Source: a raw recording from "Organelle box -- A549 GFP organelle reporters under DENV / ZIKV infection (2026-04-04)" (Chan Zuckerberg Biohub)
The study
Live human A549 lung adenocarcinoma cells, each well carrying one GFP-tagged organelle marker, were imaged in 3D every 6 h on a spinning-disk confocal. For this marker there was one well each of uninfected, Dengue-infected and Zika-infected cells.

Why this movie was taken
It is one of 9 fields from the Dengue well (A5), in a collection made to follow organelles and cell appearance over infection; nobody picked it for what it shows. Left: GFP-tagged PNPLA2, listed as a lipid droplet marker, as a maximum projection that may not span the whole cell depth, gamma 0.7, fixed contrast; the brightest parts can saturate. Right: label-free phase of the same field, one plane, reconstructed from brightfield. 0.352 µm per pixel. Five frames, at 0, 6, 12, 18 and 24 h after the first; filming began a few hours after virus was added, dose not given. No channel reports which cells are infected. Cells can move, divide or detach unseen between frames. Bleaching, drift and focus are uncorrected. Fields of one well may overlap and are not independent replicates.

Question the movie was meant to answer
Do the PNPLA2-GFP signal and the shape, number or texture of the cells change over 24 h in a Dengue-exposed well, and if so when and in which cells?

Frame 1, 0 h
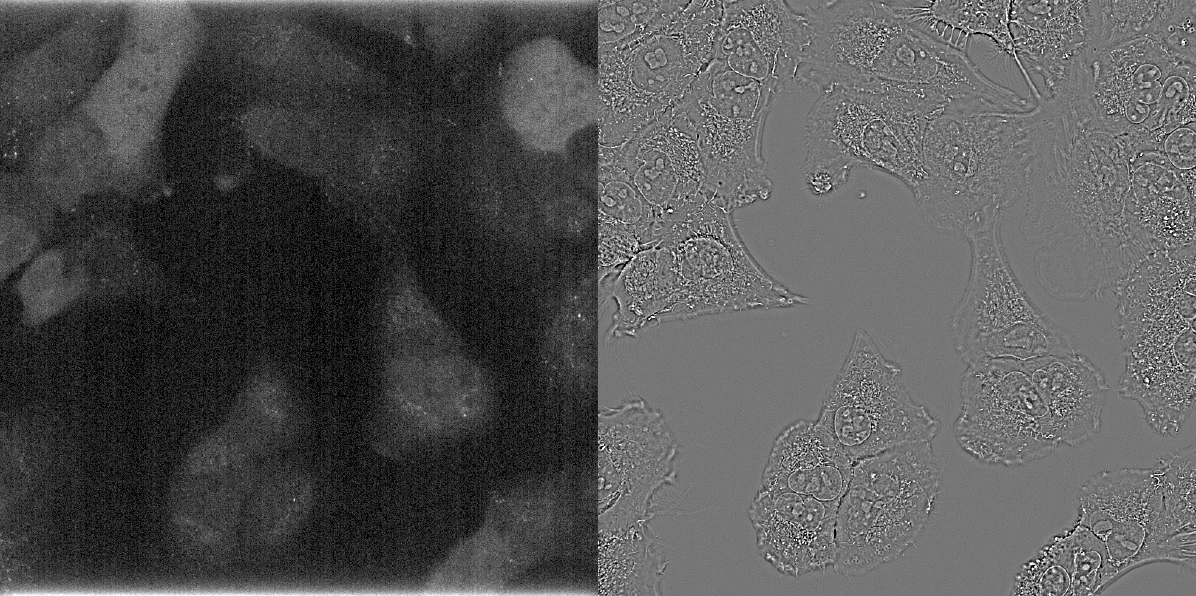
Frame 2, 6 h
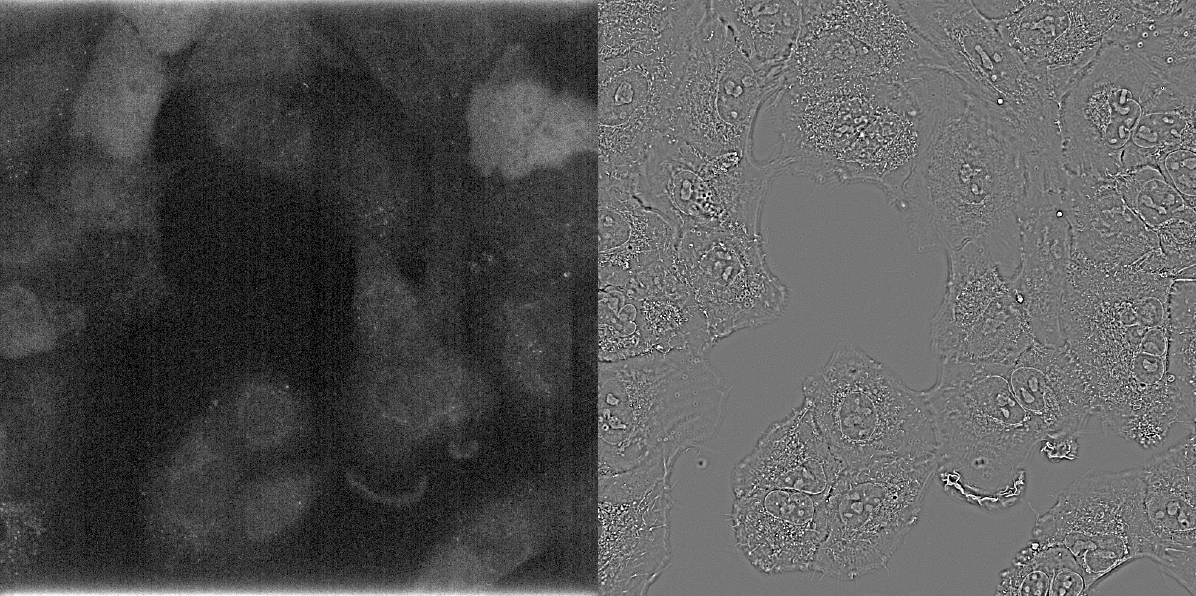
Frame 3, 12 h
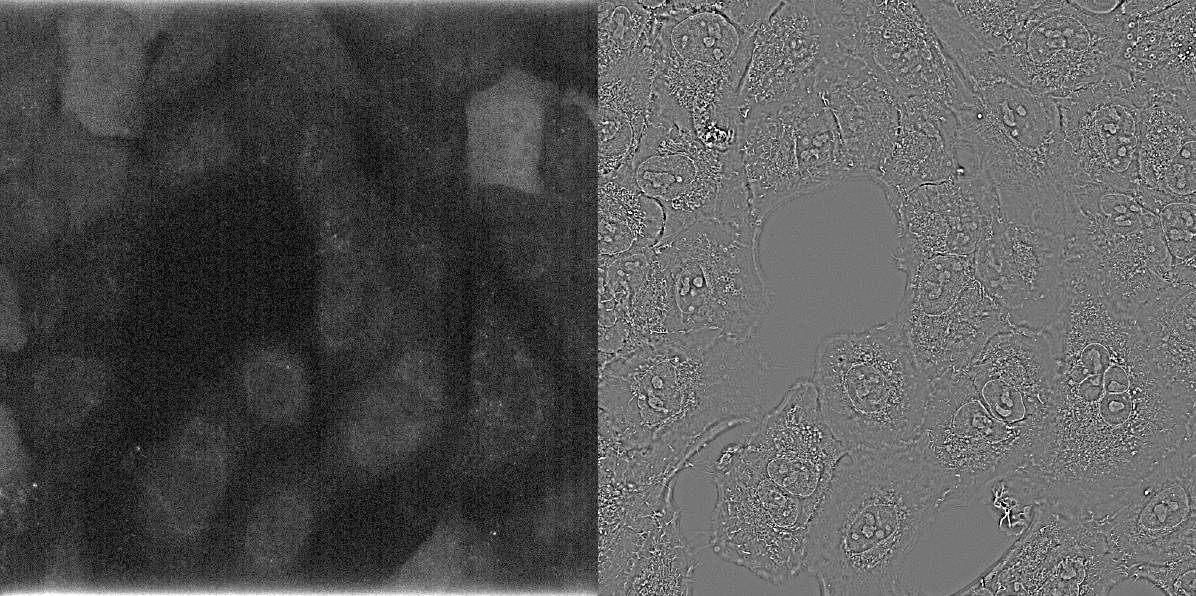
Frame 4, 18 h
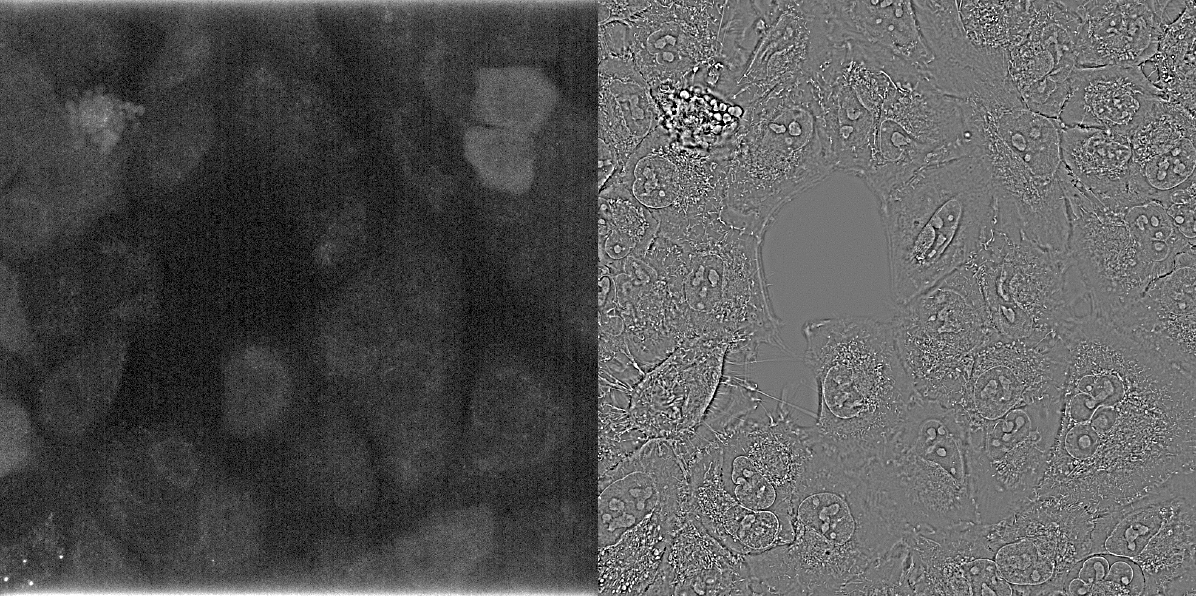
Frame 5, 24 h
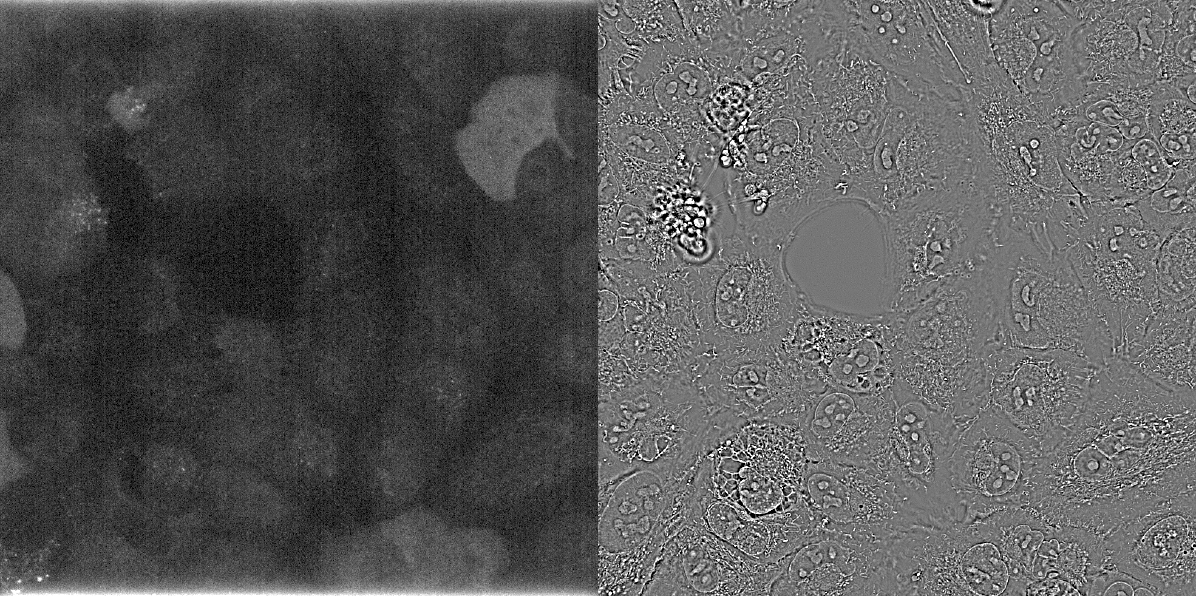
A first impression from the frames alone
Coarse vacuoles appear within 6 h in two separate cells, exclude PNPLA2-GFP and spare the nucleus. Seen: at 24 h both cells are packed with coarse vacuoles around an intact nucleus, while cells in those places had none at 18 h. Cells between and beside them look ordinary, so a field-wide focus or medium change is a poor explanation. PNPLA2-GFP is excluded from the largest vacuoles and does not ring them, which argues against lipase-coated droplets. Inference: swollen ER, enlarged endolysosomes or macropinosomes, or engulfed debris from the nearby corpses. Earlier comparison found such cells in the three Dengue fields examined at 24 h and in none of three uninfected fields. A Dengue effect is therefore plausible, but no marker shows infection and there is one well per condition.

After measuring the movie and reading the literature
Large vacuoles fill some Dengue- and Zika-exposed cells
By 24 hours of filming, eight whole lung cells across three Dengue-exposed fields and one Zika-exposed field had filled with clear bubbles around an intact nucleus, while two uninfected fields showed none, which resembles a kind of cell damage already described for Zika virus.

What is missing comes first. No viral antigen, ER, lysosome or neutral-lipid marker is available and there is one well per condition, so neither cause nor vacuole identity is tested.

What is seen: at 24 h both named cells contain clear walled compartments around nuclei with normal outlines and nucleoli; at 18 h cells at those places had ordinary granular cytoplasm. The lower-left cell is a honeycomb; the one under the gap is milder. Sharp, ordinary neighbours rule out a field-wide focus change.

It repeats. By eye, 8 whole cells are vacuolated in 4 of 4 virus-exposed fields at 24 h (main 2, DENV_2 1, DENV_0 3, ZIKV_8 2) and none in 2 of 2 uninfected fields. I saw none at 0-18 h. A closed-hole detector rises from 18 to 24 h in the virus-exposed fields (2 to 7, 3 to 24, 4 to 17, 1 to 5) and stays at 0-2 in uninfected ones. It misses the largest ZIKV_8 vacuoles, so that field rests on the eye. Vacuolation is thus not special to Dengue.

GFP exclusion is weaker than stated. One of three main-movie vacuoles is clearly dim (181 against 419 beside the nucleus); the others (248, 282) match the nuclear area (291). DENV_2 vacuoles (228-385) overlap neighbouring cells (284-374), and the ZIKV_8 gap is brighter than its vacuoles, showing uneven background. No rim was seen, but GFP is dim, reduced in size and a maximum projection, which can both fill a vacuole with out-of-plane signal and hide a thin rim. The vacuoles themselves cannot come from projection, because phase is one plane. Reconstruction could exaggerate walls, but would not select single cells. Six-hour sampling hides onset and fate.

Best explanation: virus-associated, paraptosis-like vacuolation (cause about 70%), probably dilated ER (about 55%). Opened reviews and a myoblast study document ER-derived vacuoles and caspase-independent death in Zika infection; the primary report could not be opened. Swollen endolysosomes or macropinosomes would look the same, and a well-level effect of the inoculum could act in both exposed wells.

The record does not mention vacuoles. The nearest Dengue result found is vacuolated monocytes in blood, abstract only; a live-ER Dengue paper gave no keyword hit. What is left as new is modest: the Dengue-exposed A549 case. A good next test is in the same experiment: check the NCLN and LAMP1 wells at 24 h for signal around such vacuoles, then stain for viral antigen and score replicate wells blind.

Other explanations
IDENTITY. 1. Enlarged endolysosomes or macropinosomes, about 30%: clear GFP-negative vacuoles would look the same, and A549 can make drug-induced macropinosome vacuoles (PMC9267113 abstract); nothing here separates them from ER. 2. Engulfed corpse debris, about 5%: corpses are in these fields, but compartments look empty and tile whole cells, as in DENV_2. 3. Lipid droplets, about 5%: refractile droplet clusters are present in DENV_0 from 0 h and look different; no lipid dye, so not excluded. Remainder: other or mixed. 
CAUSE. 4. Well-level effect of inoculum, medium, evaporation or light, about 20%: first seen in the same interval in both exposed wells, and one uninfected well cannot exclude it. 5. Spontaneous rare vacuolation missed in two uninfected fields, about 8%: 0 of 2 is a small control. 6. Focus, reconstruction or apoptotic blebbing, about 2%: neighbours sharp and nuclei intact.

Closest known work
Nearest opened: PMC6971992 (opened, passages), review: time-lapse and EM show extensive ER-derived vacuoles in Zika-infected cells, then paraptosis-like death, blocked by class I PI3K/Akt inhibition. Same appearance; differs in virus and has ER evidence. 
PMC7508361 (opened, passages): Zika in human myoblasts, caspase-independent vacuolation at 48 h; different cell and virus. 
PMC11546839 (opened, passages): paraptosis review; cites Zika vacuoles in epithelial cells, fibroblasts and astrocytes and says data on virus-induced paraptosis are limited. 
Monel et al. 2017 EMBO J (PMC5470047; tried, not open): the primary report, known here only through those three; may contain a Dengue comparison. 
PMC9640912 (opened, keyword only): live ER reporter in Dengue infection; no match for vacuol, swell or dilat. 
PMC9431523 (opened, keyword only): Zika in A549 by impedance; no vacuole match. 
PMC8121593 (abstract only): Dengue exposure vacuolates monocytic phagocytes; different cell. 
PMC9555206 (abstract only): heparin blocks Zika vacuoles in neural progenitors. 
PMC9267113 (abstract only): drug-induced methuosis in A549. 
Left as new: the Dengue-exposed A549 case, with its single-interval onset.

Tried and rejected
Coarse-texture score: rises at 24 h in all 4 virus-exposed fields (23.6 to 27.7, 19.0 to 23.5, 19.9 to 30.1, 14.1 to 24.6), but also counts corpses, and one uninfected field rose too (12.8 to 16.0; the other fell, 16.6 to 13.0), so not used as proof. Closed-hole detector: kept as support, but misses the large ZIKV_8 vacuoles. GFP exclusion as proof against lipid: dropped as a strong argument, since exclusion is equivocal in DENV_2 and in smaller main vacuoles. Fraction of vacuolated cells: not computed, cells not segmented. DENV_6, Zika_5, Zika_7 and uninfected_2 not opened (limit of five); the first reader's third uninfected field was therefore not rechecked.

